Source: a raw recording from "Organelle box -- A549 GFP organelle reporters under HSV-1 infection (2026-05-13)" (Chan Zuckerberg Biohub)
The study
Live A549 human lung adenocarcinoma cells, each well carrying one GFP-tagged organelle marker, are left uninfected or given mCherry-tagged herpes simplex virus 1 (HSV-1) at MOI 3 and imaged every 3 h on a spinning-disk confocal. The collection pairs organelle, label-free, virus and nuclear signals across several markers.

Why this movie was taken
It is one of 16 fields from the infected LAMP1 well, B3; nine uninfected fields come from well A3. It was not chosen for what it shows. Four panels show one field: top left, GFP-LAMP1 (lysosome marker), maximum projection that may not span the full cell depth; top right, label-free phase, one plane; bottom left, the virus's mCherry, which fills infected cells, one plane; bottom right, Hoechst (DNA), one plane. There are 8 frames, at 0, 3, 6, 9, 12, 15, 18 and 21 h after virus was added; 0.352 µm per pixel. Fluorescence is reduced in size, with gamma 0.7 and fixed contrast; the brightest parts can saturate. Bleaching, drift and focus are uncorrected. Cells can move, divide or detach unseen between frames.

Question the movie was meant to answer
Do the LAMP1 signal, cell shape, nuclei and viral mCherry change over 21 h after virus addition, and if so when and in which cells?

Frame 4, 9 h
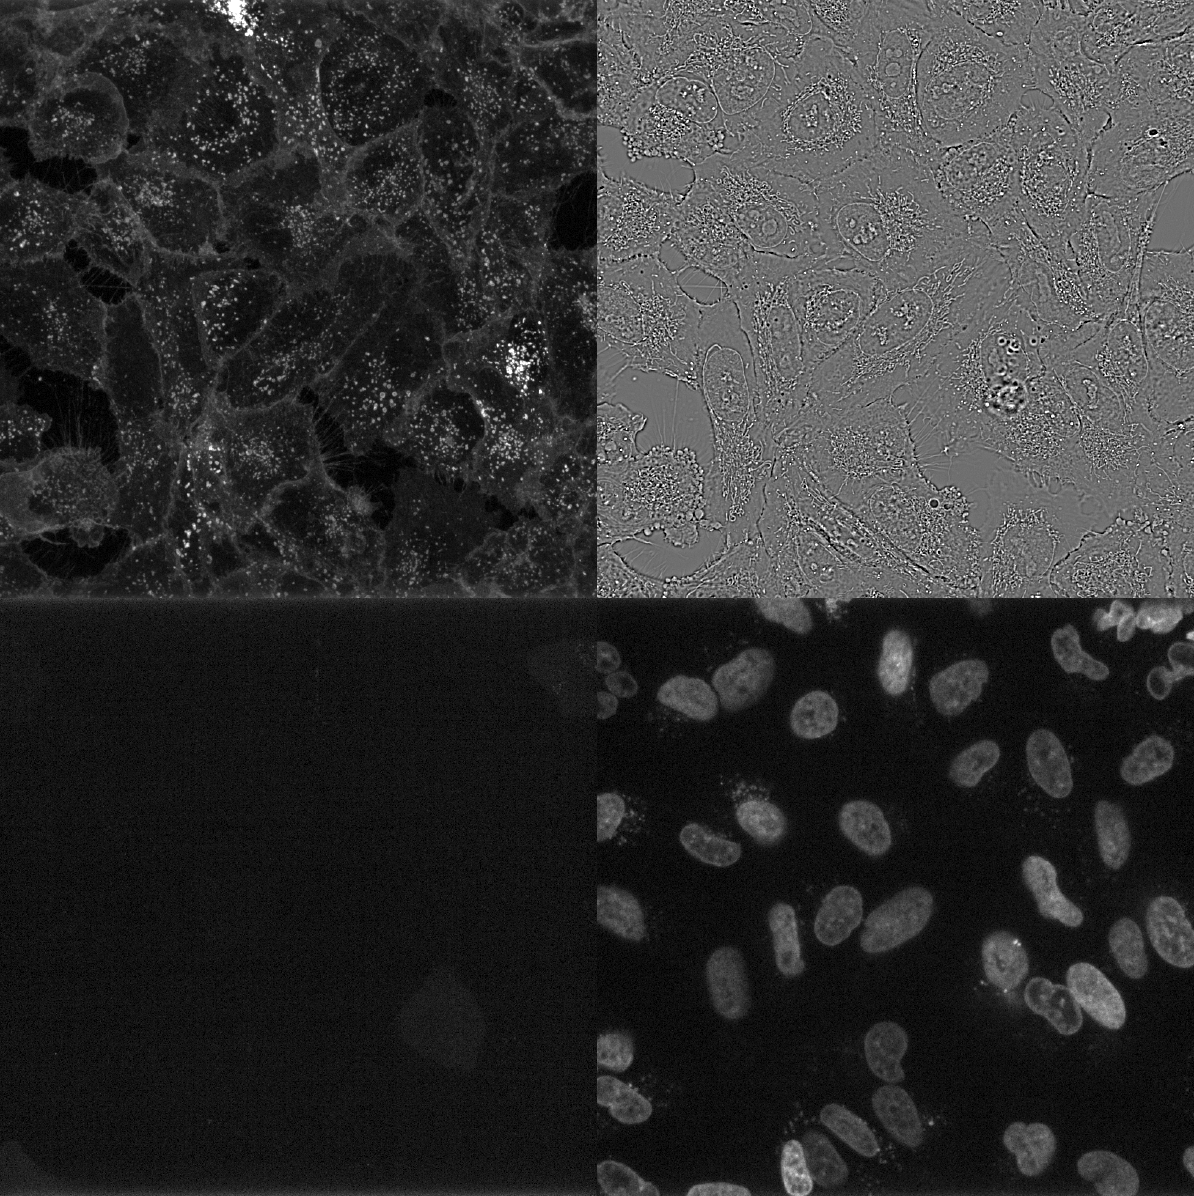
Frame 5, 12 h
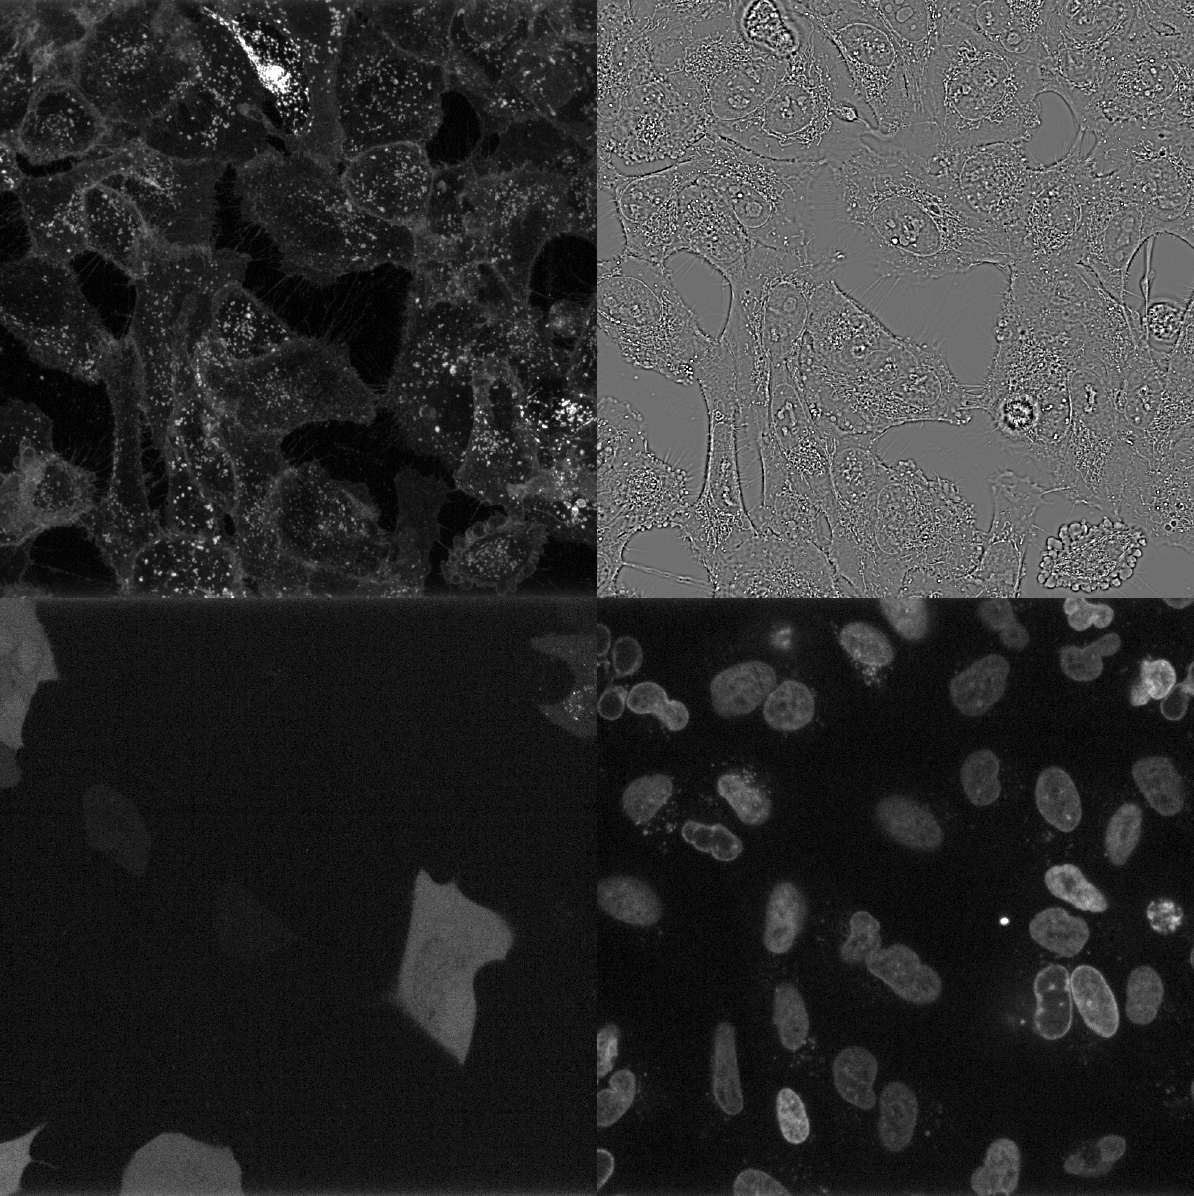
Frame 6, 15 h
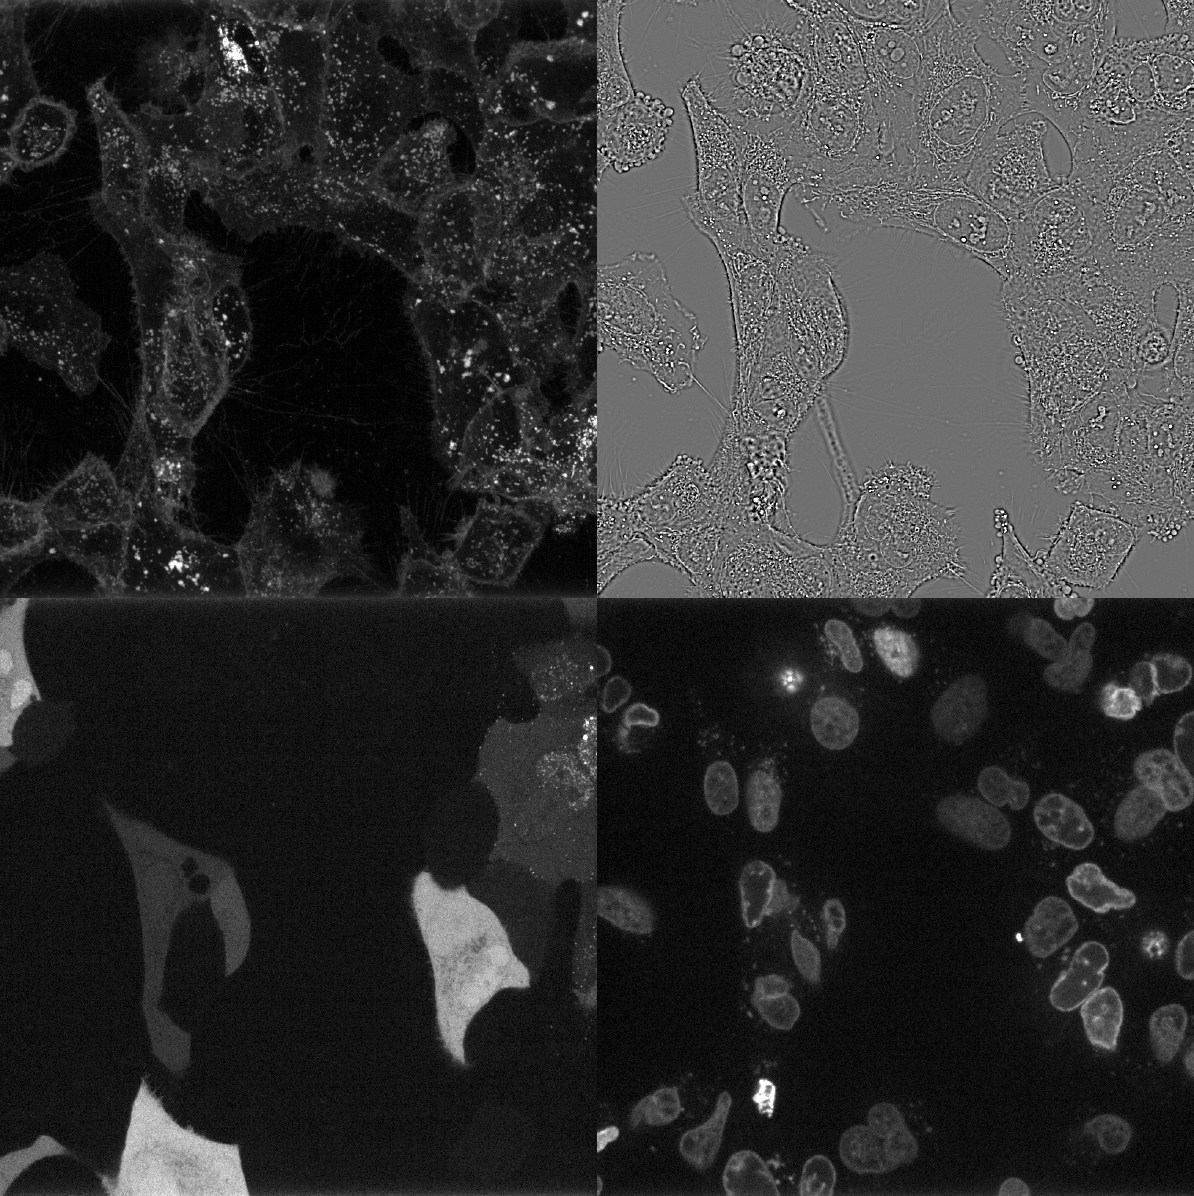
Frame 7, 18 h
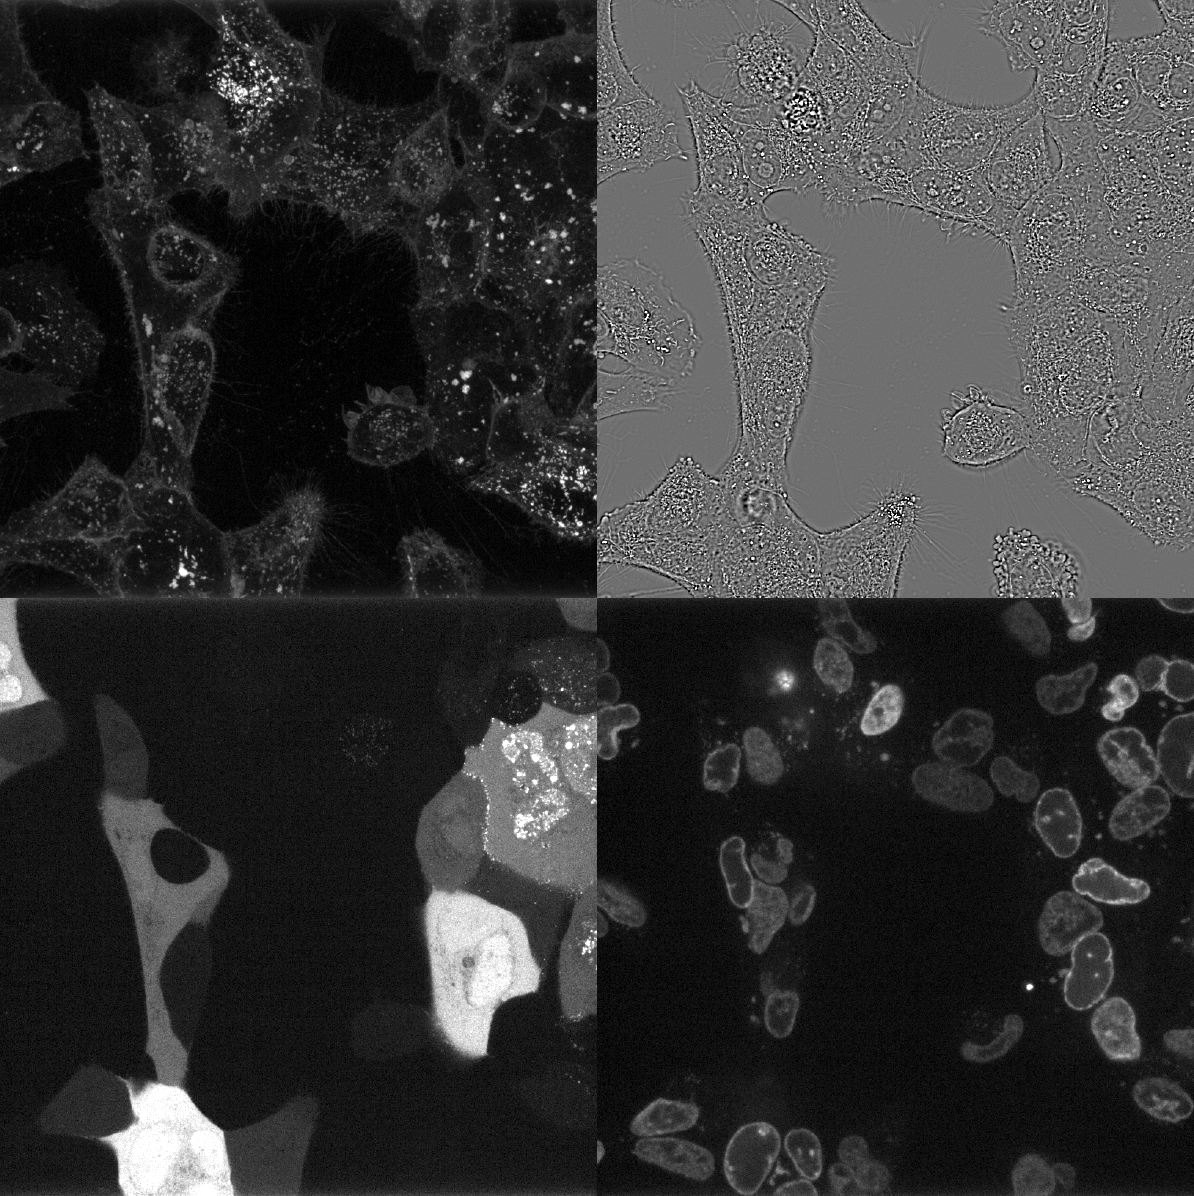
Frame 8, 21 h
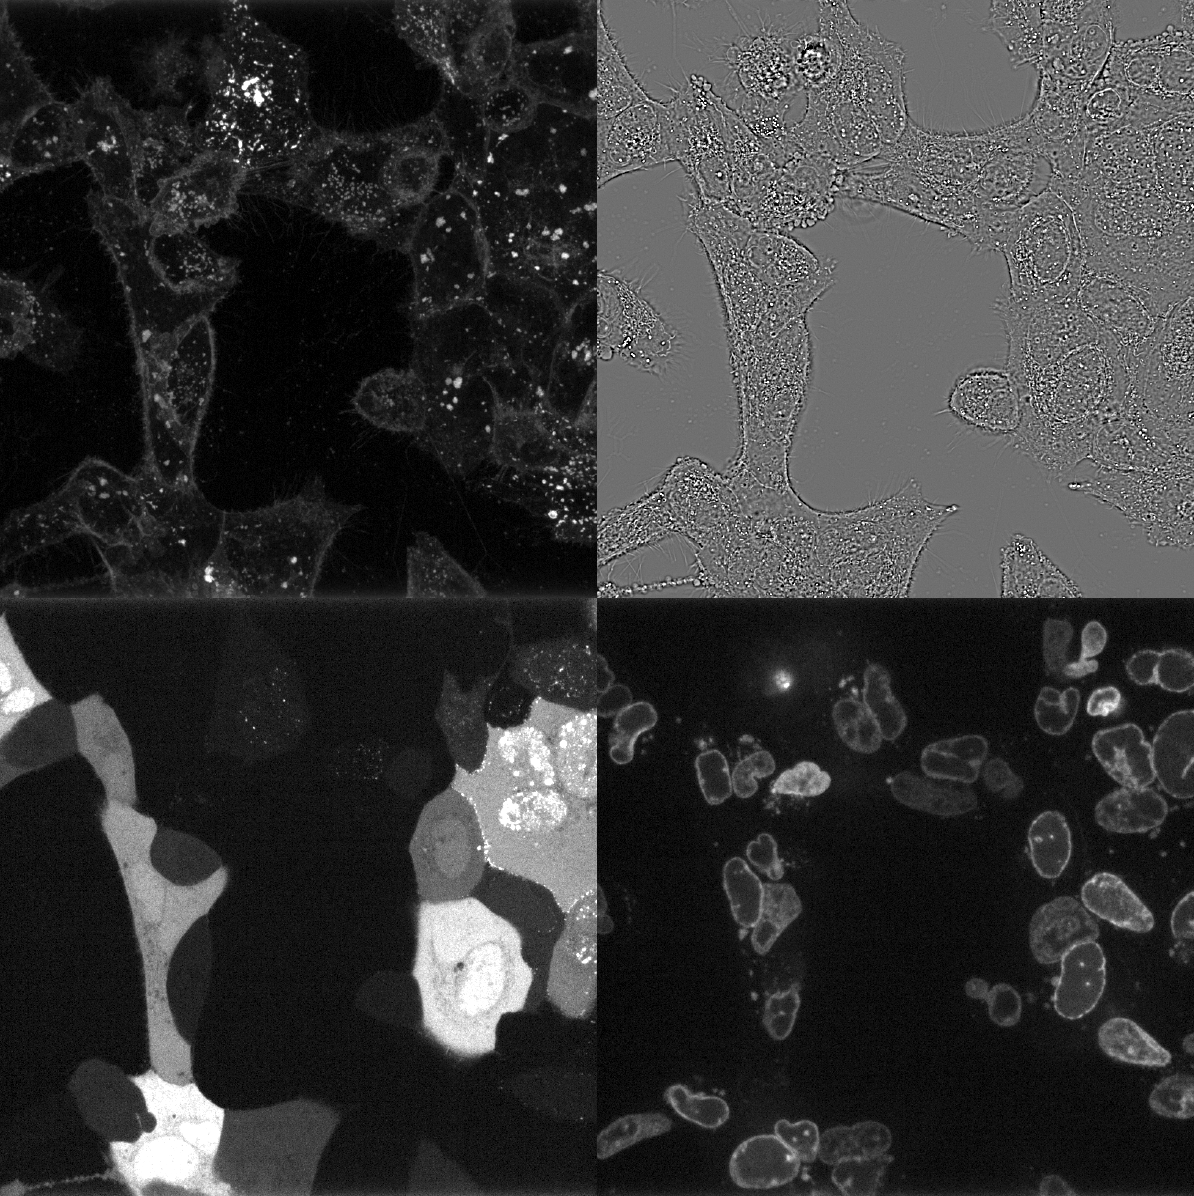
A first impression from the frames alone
Viral puncta line the cell border where the punctate cell meets its neighbours. Small mCherry puncta form a beaded line along the border, sparse at 15 h and much clearer at 18 and 21 h as the nuclear clusters brighten. HSV-1 is known to direct particles to lateral contacts for cell-to-cell spread. A line that appears after nuclear puncta would fit export and delivery to junctions, but this is inference. Aggregates, retained membrane fragments or particles stuck outside the cell remain possible. The adjoining neighbour is diffusely positive without an obvious matching nuclear cluster.

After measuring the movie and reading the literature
Herpesvirus-coloured dots line an infected cell's border
In one infected lung cell whose nuclei are full of bright viral dots, similar dots also line the cell's edge late in infection, which fits the known build-up of new herpesvirus particles at the cell surface, although this movie cannot show that they go to cell contacts in particular.

First, what failed. The reader's key idea, that dots are delivered to cell contacts, is not supported by counting. The main cell has almost no free edge. In the one other punctate cell measured (field_B_3_9), contact and free edges did not differ significantly (11 in 98 µm against 3 in 46 µm, p = 0.57; also p = 0.86). No stain or fast imaging exists to show that the dots are capsids or that they move.

The dots themselves are real. They line the border of a cell, probably a syncytium since at least three punctate nuclei share one cytoplasm, at upper right. After straightening the rim and removing the edge step, it carries 15 dots in 66 µm at 18 h and 20 in 91 µm at 21 h. Six diffuse cells give 14 in 873 µm, although the same test finds 73-100% of artificial dots added to these rims. Two uninfected fields give none of comparable brightness. An earlier control of mine was invalid because its threshold passed the display ceiling, and is withdrawn. Dots are few at 15 h and more by 18 h; no further rise to 21 h is shown, and many saturate.

Projection and processing: mCherry is one plane, so projection did not stack these dots, but one plane cannot place them inside, outside or between cells. Reduction, gamma and saturation affect brightness and the splitting of close dots; they do not explain their absence from diffuse rims. Three-hour sampling hides arrival.

In infected cells, HSV-1 capsids form in the nucleus and enveloped particles leave at the surface. Peripheral gathering of viral particles is therefore the best reading, about 70%. Peripheral protein aggregates are possible. So are mCherry-holding endosomes or lysosomes: overlap with LAMP1 was 0.41 at 21 h and 0.13 at 18 h, against shifted controls near zero. Also against a simple rule, dim punctate cells in two fields show no border line by eye, and the archive names no fusion partner. Why diffuse and punctate cells coexist is untested.

An apparent excess on one seam, beside a neighbour that lights up between 15 and 18 h, was largely threshold bias and is not significant in the fairer test (p = 0.08 and 0.62).

The nearest paper, PMC10883806, shows tagged HSV-1 particles accumulating at the periphery and at contacts with one-minute imaging and known tags. Only the A549 setting is added here, in two cells from one well. The finding is ordinary and scored low.

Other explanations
(1) Aggregates of a fusion protein without capsids, about 14%. For: VP26 fusions aggregate, depending on tag and cell type, sometimes late (PMC3432071). Against: those described are nuclear. (2) Lysosomal or endosomal mCherry, or GFP bleed-through, about 10%. For: pixelwise correlation of the two fine-structure channels on the seam at 21 h was 0.41 (shifted controls 0.00, SD 0.11). Against: 0.13 at 18 h (shifted -0.02, SD 0.08, itself about 2 SD); LAMP1 at dots equals the seam median; many bright LAMP1 bodies lack mCherry. Not excluded, as LAMP1 is a projection and mCherry one plane. (3) Membrane folds filled with diffuse mCherry, about 4%. Against: peaks exceed cytoplasm and diffuse rims have few spots. (4) Edge or filter artefact, about 2%. Crude difference-of-Gaussians did make false rim spots, but the straightened-rim test with added spots does not depend on the step edge.

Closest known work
PMC10883806 (opened): live HSV-1 with mRFP-VP26 and gM-pHluorin. Particles accumulate at the cell periphery and at cell-cell contacts in several cell types but not PK15; cells were chosen for nuclear capsid signal, and puncta along contacts grew into clusters over 2.5 h (text on Fig. 10; its caption describes the accumulation). Same: peripheral dots after nuclear puncta, increasing over hours. Differs: known capsid and envelope tags, 60 s frames, Vero and other cells, 5-8 h. Left as new here: only A549 cells, and that is minor. PMC8704881 (passages opened): review of delivery to junctions. PMC3432071 (passages opened): nuclear VP26 aggregates. PMC11915863 (passages opened): mCherry-VP26 in mouse skin. PMC5215335 and PMC11406995: search listings only, not opened.

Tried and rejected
Automatic free/contact calls by phase smoothness misassigned edges and merged cells. Difference-of-Gaussians gave false spots on bright rims. My first 'brighter than cytoplasm' control was withdrawn: for the 21 h bright cell its threshold (220 + 5 x 11.3) lay above the 255 ceiling, so its zero was empty, and for the B_3_9 bright cell it was close to the ceiling. Replaced by a check with added test spots. A check limits: the running median can hide dots where beads are nearly continuous, so the syncytium is probably under-counted; dropping near-nuclear rim shortens seams; the 21 h bright-cell contour strays inside the cell; two seeds failed and were left out.

